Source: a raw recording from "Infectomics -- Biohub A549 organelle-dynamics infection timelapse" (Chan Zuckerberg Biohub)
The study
The archive collects 3D time-lapses of live A549 human lung adenocarcinoma cells carrying fluorescent reporters, filmed on Mantis, a combined label-free and light-sheet fluorescence microscope. With this marker, 81 fields were filmed in each of three wells: uninfected (B2), Dengue virus at MOI 5 (B3) and Zika virus at MOI 5 (B4).

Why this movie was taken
It is one of the uninfected control fields (well B2, no virus or vehicle added), for comparison with the infected wells; it was not chosen for what it shows and may be uneventful. Left panel: fluorescence, green = CAAX-mScarlet (plasma membrane), magenta = H2B-IFP (nucleus). Right panel: label-free phase of the same field, one plane. 0.260 µm per pixel; 11 frames, 120 min apart, 5 h to 25 h after the other wells were infected (taking the archive's 'hours post perturbation' as the first frame). Fluorescence is a projection that may not span the cells' whole depth, shown with gamma 0.7 and fixed contrast; the brightest parts can saturate. No correction for bleaching, drift or focus. No channel reports infection. Fields of one well can overlap, so they are not independent replicates.

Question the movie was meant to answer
How do the membranes, nuclei and label-free appearance of uninfected A549 cells behave over these 20 h, as a baseline for the infected wells?

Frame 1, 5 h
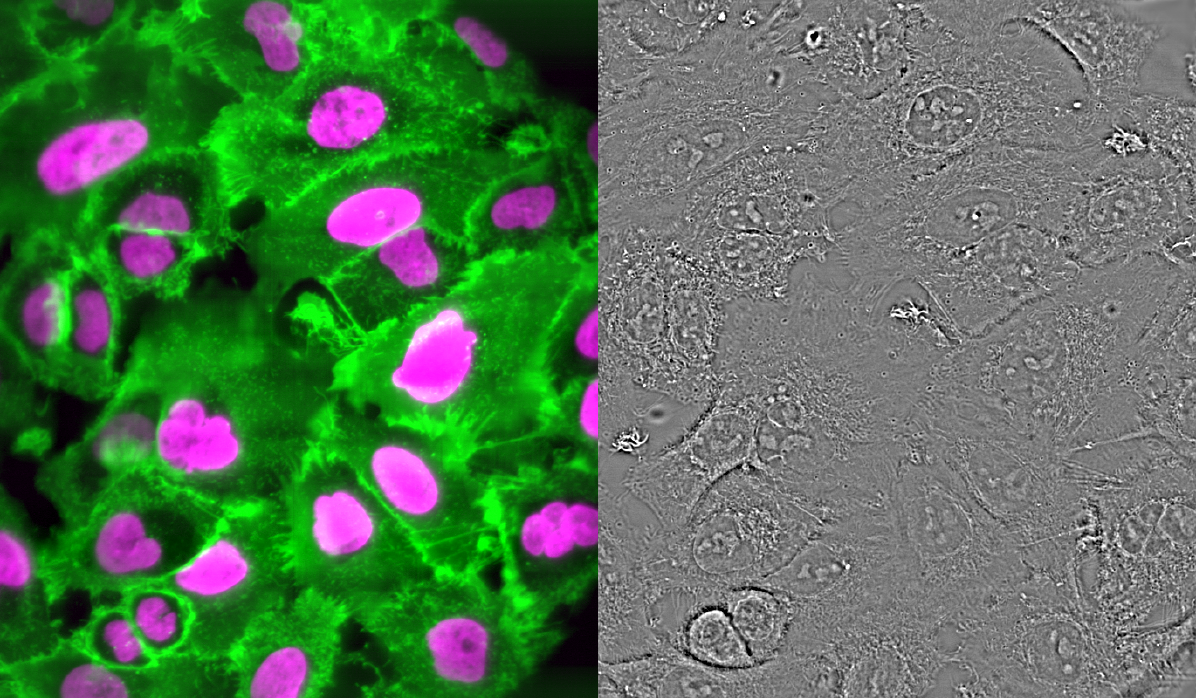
These are A549 cells, a lung adenocarcinoma line of alveolar epithelial origin, spread as a nearly continuous sheet. CAAX-mScarlet carries a prenylation motif that anchors it in the plasma membrane's inner leaflet, so it outlines contacts, protrusions and some internal vesicles; H2B-IFP is built into nucleosomes and reports chromatin. Such cells normally crawl, remake contacts and divide about once a day. With no virus added, this well asks how much shape change, division and death occurs anyway.

At 5 h the sheet is healthy and mostly in interphase: chromatin is decondensed, no chromosome plates are visible, and phase shows prominent nucleoli and granular cytoplasm, probably rich in mitochondria and vesicles. Neighbours meet along membrane seams, while spiky fringes suggest filopodia or retraction fibres at margins bordering or overlapping others. A few gaps remain for spreading. Two small, rounded, phase-bright cells pressed together are probably recently divided sisters, still to flatten; other close pairs may be older sisters. Several nuclei are lobed, so irregular nuclei already belong to the uninfected baseline, and H2B brightness varies, probably through uneven reporter expression or DNA content. Membrane-rich clumps without nuclei, rough in phase, are probably remnants of dead cells.

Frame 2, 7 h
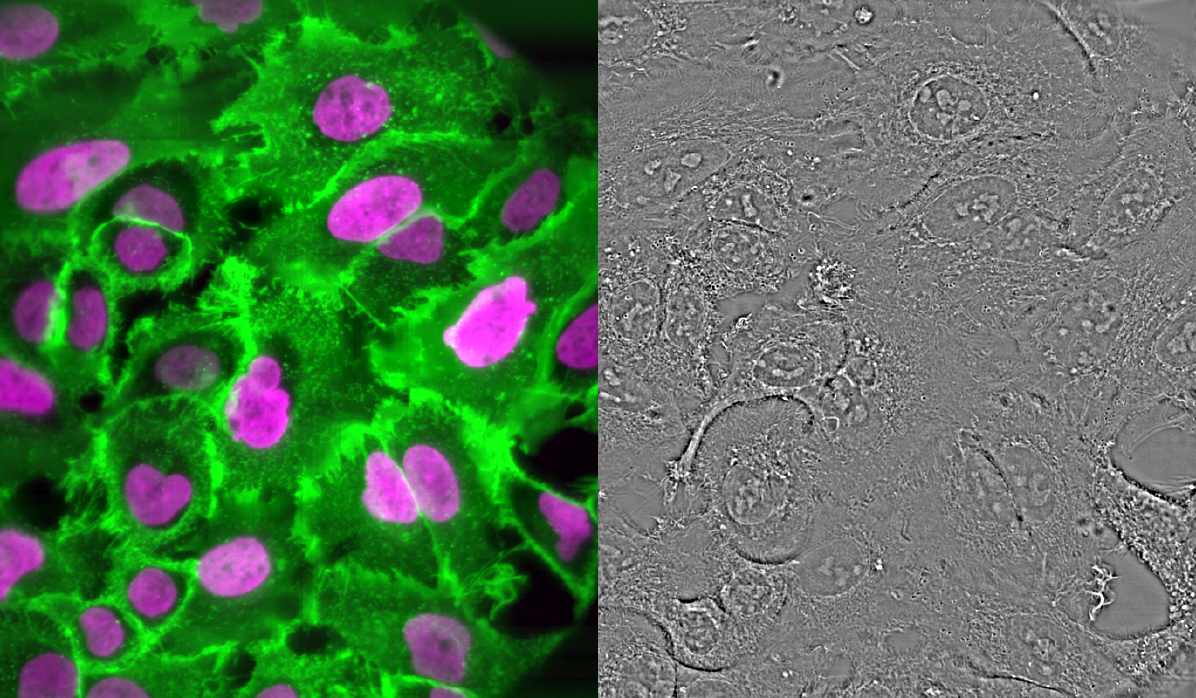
The sheet is remodelling through crawling and contraction, with no mitotic figure or unmistakable new death in this interval. The two small, rounded cells have moved apart, their nuclei from about 10 to 16 µm, and lost much of their bright phase rim, as expected for daughters re-spreading after division, which supports that earlier reading.

Elsewhere, a dim nucleus and its lobed neighbour have travelled far in roughly the same direction, about 25 and 18 µm in two hours, so these cells are migrating rather than jostling. The lobed nucleus has turned and changed outline, now bearing a rounded bud; its lobes are probably deformed by cytoskeletal forces over a misshapen lamina. Two other neighbours have drawn their nuclei up against a shared membrane seam, so this closeness comes from movement, not a new division.

At one edge, a granular cell now has concave margins beside open gaps, suggesting actomyosin retraction between remaining adhesions. Fringed membrane and a trailing tangle there may be retraction fibres. H2B is dimmer by about a fifth, as in other fields of this well, so its clearer texture need not mean chromatin reorganisation.

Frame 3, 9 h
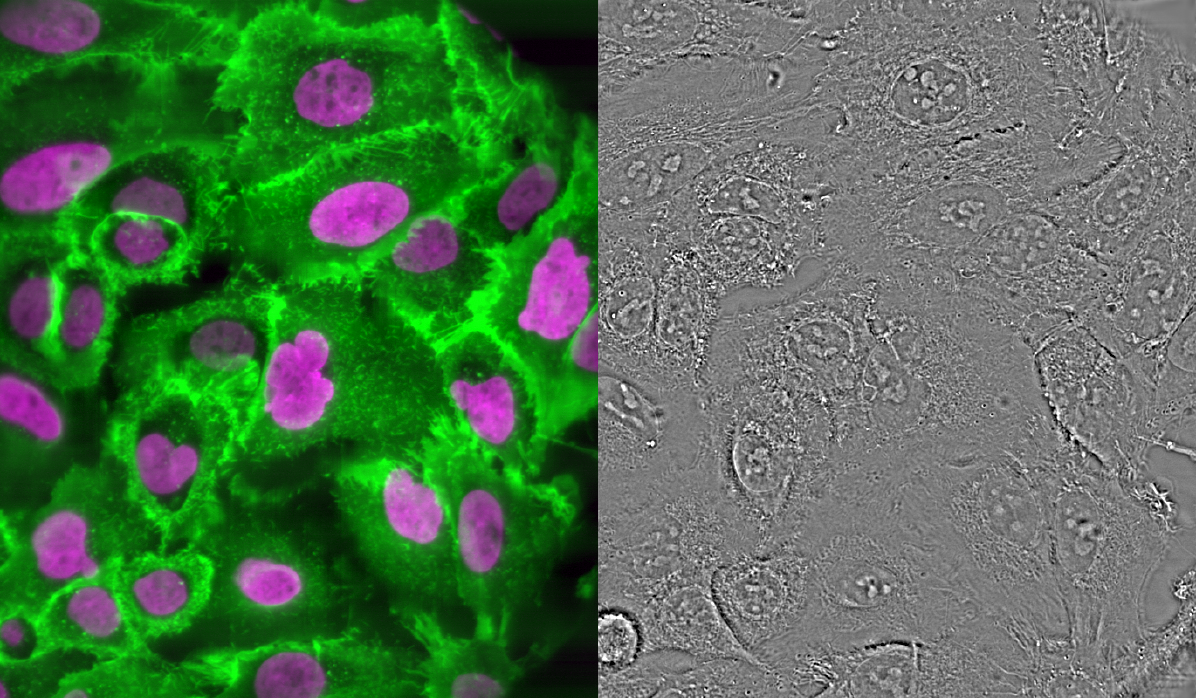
Uninfected cells are exchanging neighbours within the sheet, and adhesion between them looks reversible. The granular cell beside the gaps has probably crawled about 36 µm inward: a similarly granular cell with a notched nucleus now sits between neighbours, while a membrane tangle remains near its former position. This fits the earlier retraction reading, although two-hour sampling leaves its identity inferred.

The two cells whose nuclei abutted at a seam have drawn those nuclei apart, so that closeness was temporary. Another lobed nucleus has become more deeply indented as its cell shifts, probably through cytoskeletal load on a compliant lamina; its chromatin stays decondensed. The cell with the heart-shaped nucleus has narrowed to a tapered end, suggesting contraction and polarisation. The re-spreading sisters remain small.

A rounded, phase-bright cell has appeared at the field edge with a small nucleus. No chromosome plate is visible, so recent division, detachment and early death all remain possible.

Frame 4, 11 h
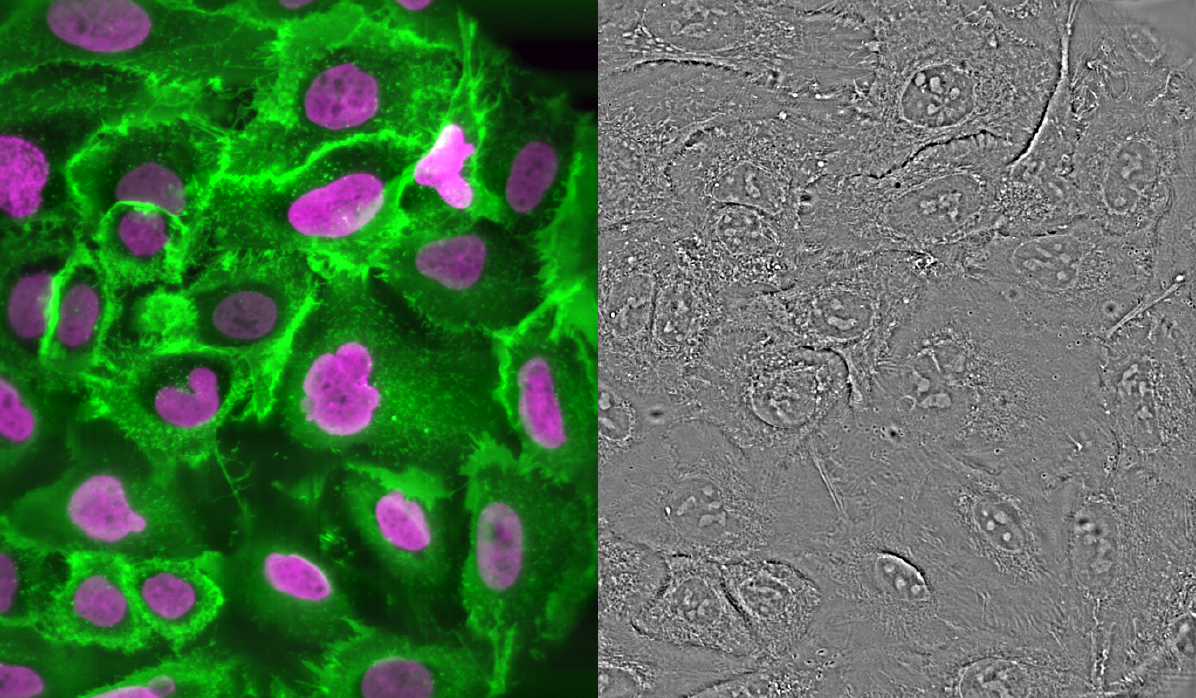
The sheet is closing gaps by migration while one cell enters mitosis. At one edge, the large oval nucleus seen since 5 h has become coarsely speckled, its H2B gathered into thread-like clumps and its nucleoli no longer evident in phase; this is probably prophase, the chromosomes condensing before the cell rounds.

The cell with the heart-shaped nucleus has crawled about 18 µm toward its dim-nucleus neighbour, leaving thin strands behind that are probably retraction fibres. Its nucleus has bent into a horseshoe, whereas the large multilobed nucleus has shifted about 11 µm with its lobes largely intact. Some lobes therefore change with cell movement while others look more fixed, and neither needs infection.

A narrow cell now squeezes among neighbours near the upper margin, with an exceptionally bright, three-lobed nucleus and a long phase-dense tail. It probably migrated in while its rear stayed adherent. Chromatin compaction, a thicker nucleus or high H2B expression could explain the brightness; it shows no clear chromosome plate or fragmentation.

The rounded cell seen at 9 h is gone; a flat cell with an equally dim nucleus about 14 µm away at the same edge may be it, re-spread, but this is unproven.

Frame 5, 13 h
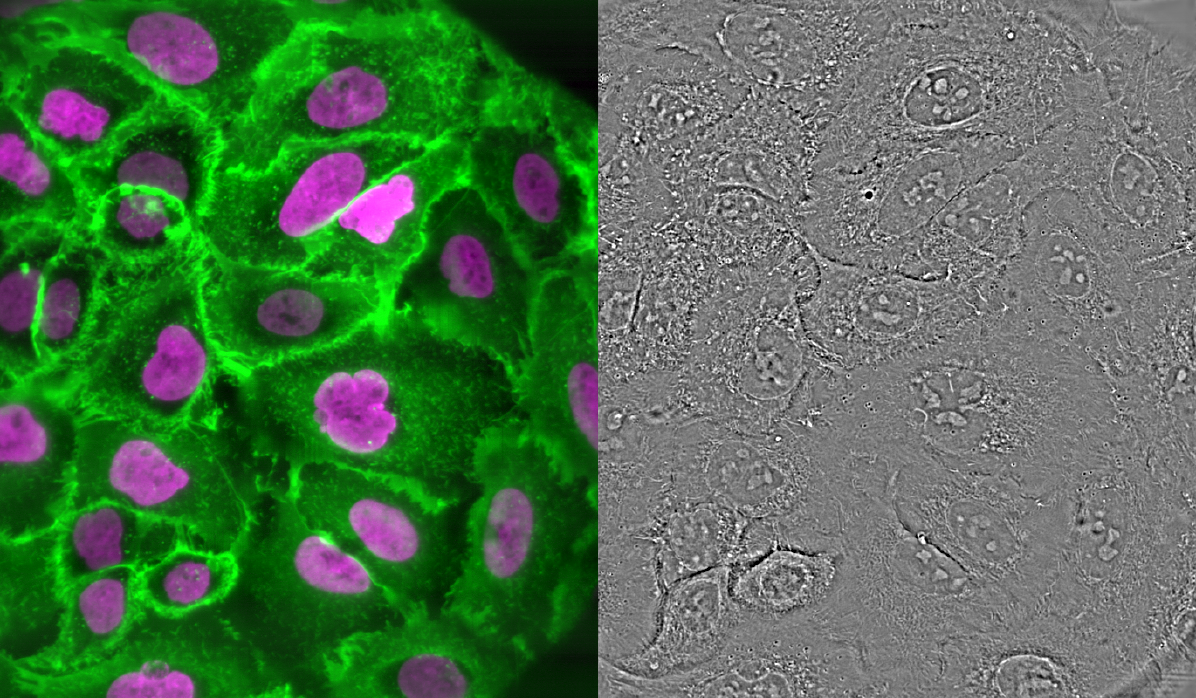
The sheet is still tightening through migration, and one cell has very probably divided. Where the edge nucleus looked prophase-like at 11 h, two similarly bright, irregular nuclei now lie in adjacent cells with membrane between them. Crumpled outlines fit daughter nuclei still rebuilding, and condensed chromatin two hours earlier makes division likelier than a cell crawling in from outside.

The narrow cell has pulled in its long tail and moved about 21 µm, pressing its nucleus against a neighbour's across a membrane seam. Phase now shows nucleoli in that nucleus, so it is in interphase; high H2B expression or thickness explains its brightness better than mitotic compaction.

The horseshoe nucleus has relaxed to a bean shape as its cell spread, so that bend was reversible. The multilobed nucleus keeps its deep clefts, probably a structural defect. Two lower cells have met at a new seam. Below the budded nucleus, a third small cell with a dimmer nucleus has joined the two small sisters, probably crawling in from the field edge; one sister is compact with a strong phase rim, but does not look mitotic.

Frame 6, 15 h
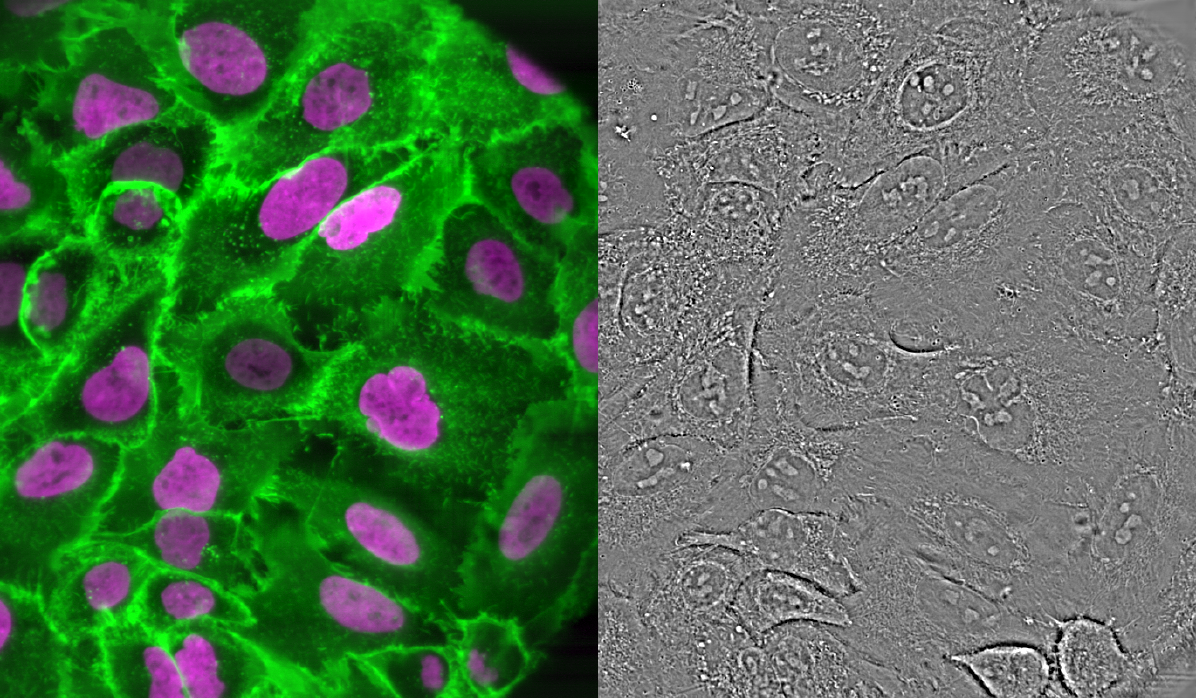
The sheet keeps shuffling, and here it catches a cell finishing mitosis. Near the lower edge, where one large nucleus lay at 13 h, two compact, phase-bright cells sit side by side. Their H2B forms two small, dense bars about 10 by 6 µm, facing each other 12 µm apart, each covering less than a third of the earlier nucleus. This is chromatin still packed from anaphase, so the cells are probably in telophase or just past it, with bright membrane where they part.

A further division is possible at the lower left: two irregular, equally bright nuclei now flank a membrane seam where one broad nucleus with a bubble-like bleb lay, though an arrival from outside is not excluded.

The dim-nucleus cell has crawled about 16 µm away from the bright-nucleus pair, leaving gaps and concave, fringed margins that suggest rear retraction. One small cell has pushed about 22 µm sideways until its nucleus abuts the budded nucleus across a seam, while a compact neighbour has lost its thick membrane rim and spread into a wedge.

The exceptionally bright nucleus has largely lost its lobes and elongated, implying reversible deformation. The multilobed nucleus travelled about 12 µm with its clefts intact, strengthening the case for a fixed defect.

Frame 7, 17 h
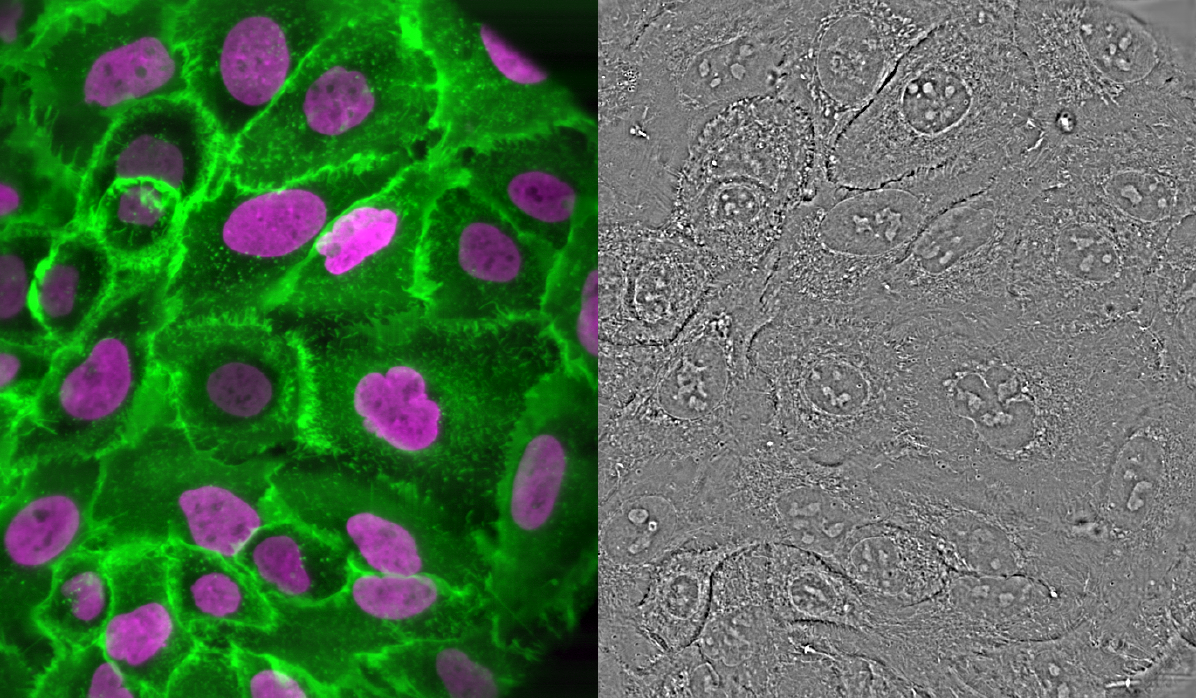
The sheet is closing gaps again by spreading and crawling, with no mitotic figure or clear new death. The dim-nucleus cell has refilled the space beside it, replacing its concave margins with broad, fringed borders, so its retraction was brief. Meanwhile, the small cell has pushed about 27 µm farther along the lower row. The budded nucleus moved about 12 µm the same way and stays pressed against it; its bud has flattened into an angular outline, suggesting another reversible deformation. The two lower nuclei have come together again.

The compact, phase-bright cells at the lower edge are gone, and one flatter, broader nucleus lies nearby. This fits a re-spreading daughter; its partner has probably left the field or is no longer recognisable.

Near the upper left, a membrane ring still encloses a nucleus beside a dim, dented one, now within a more rounded outer cell. This could be overlap or cell-in-cell entry; the projection cannot decide. The multilobed nucleus keeps its clefts.

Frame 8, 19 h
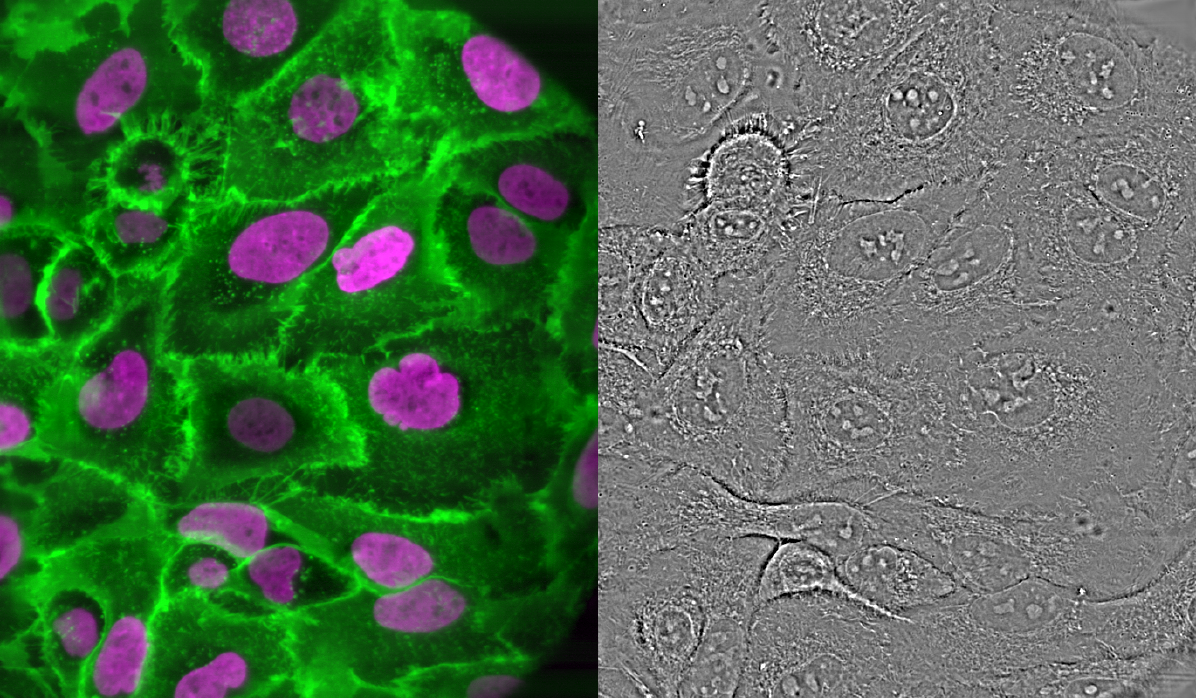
The sheet now shows its clearest mitotic figure so far. In the upper-left pair, the cell with the dim, dented nucleus has rounded to about 20 µm across, with radial CAAX-mScarlet strands running to its former footprint. These are probably retraction fibres, which in other cells keep a memory of the interphase shape and help position the spindle (PMC7614879). Its H2B has condensed into a ragged clump about 9 by 7 µm and nucleoli are not evident in phase, fitting prometaphase or metaphase. Apoptosis is less likely without obvious blebs or smooth chromatin fragments. The clump's dimness may reflect low expression, since this nucleus was already dim, or a tall cell partly outside the projection.

Its partner now lies alongside, with its own outline and an interphase nucleus. The earlier ring was therefore probably overlap, or a partial engulfment undone by rounding, rather than lasting cell-in-cell entry.

Elsewhere, the dim-nucleus cell crawled about 11 µm, two right-hand nuclei closed on a seam, and a small lower cell contracted into a pointed, phase-dense wedge. The multilobed nucleus kept its clefts.

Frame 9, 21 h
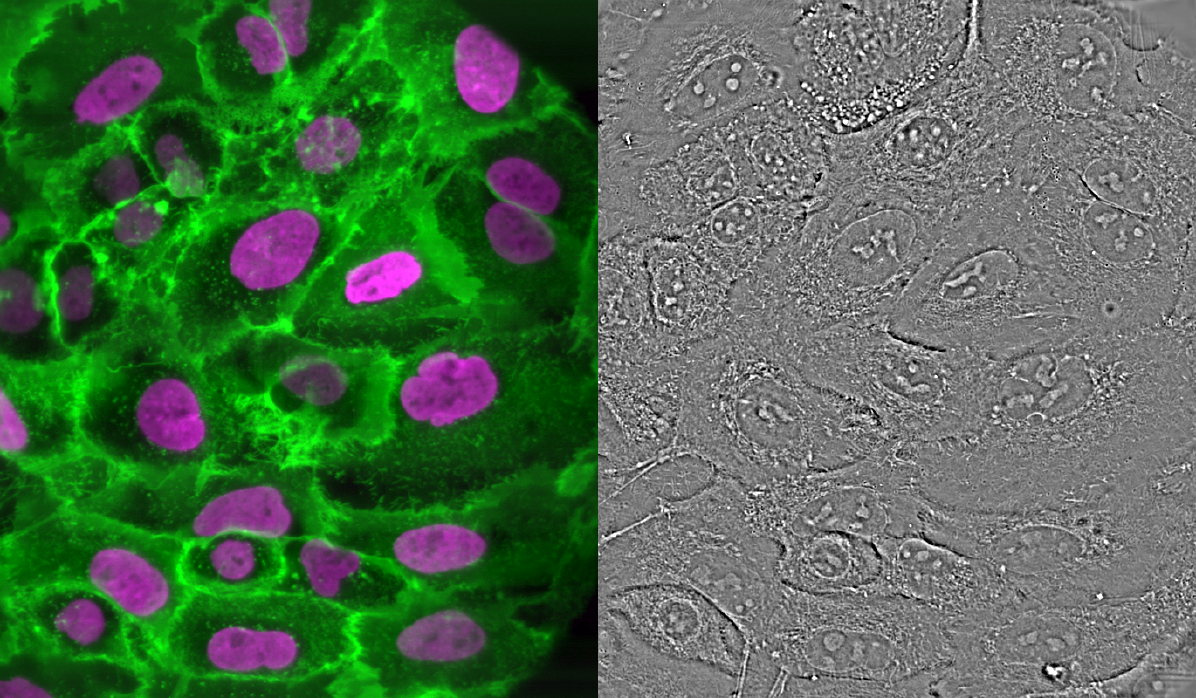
The rounded mitotic cell has completed division and its daughters have already re-spread. Where it stood, two small, dim, decondensed nuclei now lie about 15 µm apart beside the former partner's nucleus, and phase shows nucleoli re-formed in both. That confirms mitosis over apoptosis and puts anaphase, cytokinesis and nuclear rebuilding within two hours. The daughters' dimness favours low H2B expression as the reason the mitotic clump looked faint. A bright membrane spot near them could be a midbody, but this is unproven.

At the upper margin, two smaller, equally bright nuclei flank a new seam where one large nucleus was visible, beneath a granular, textured cell: another probable division, although an arrival from outside is not excluded.

The dim-nucleus cell crawled about 18 µm, leaving a dense tangle of probable retraction fibres, while its bean-nucleus neighbour followed by about 15 µm, its nucleus rounding. The phase-dense wedge cell relaxed into an oval, so that contraction was brief; the large nucleus above curves around it, consistent with local pressure. The multilobed nucleus remains cleft.

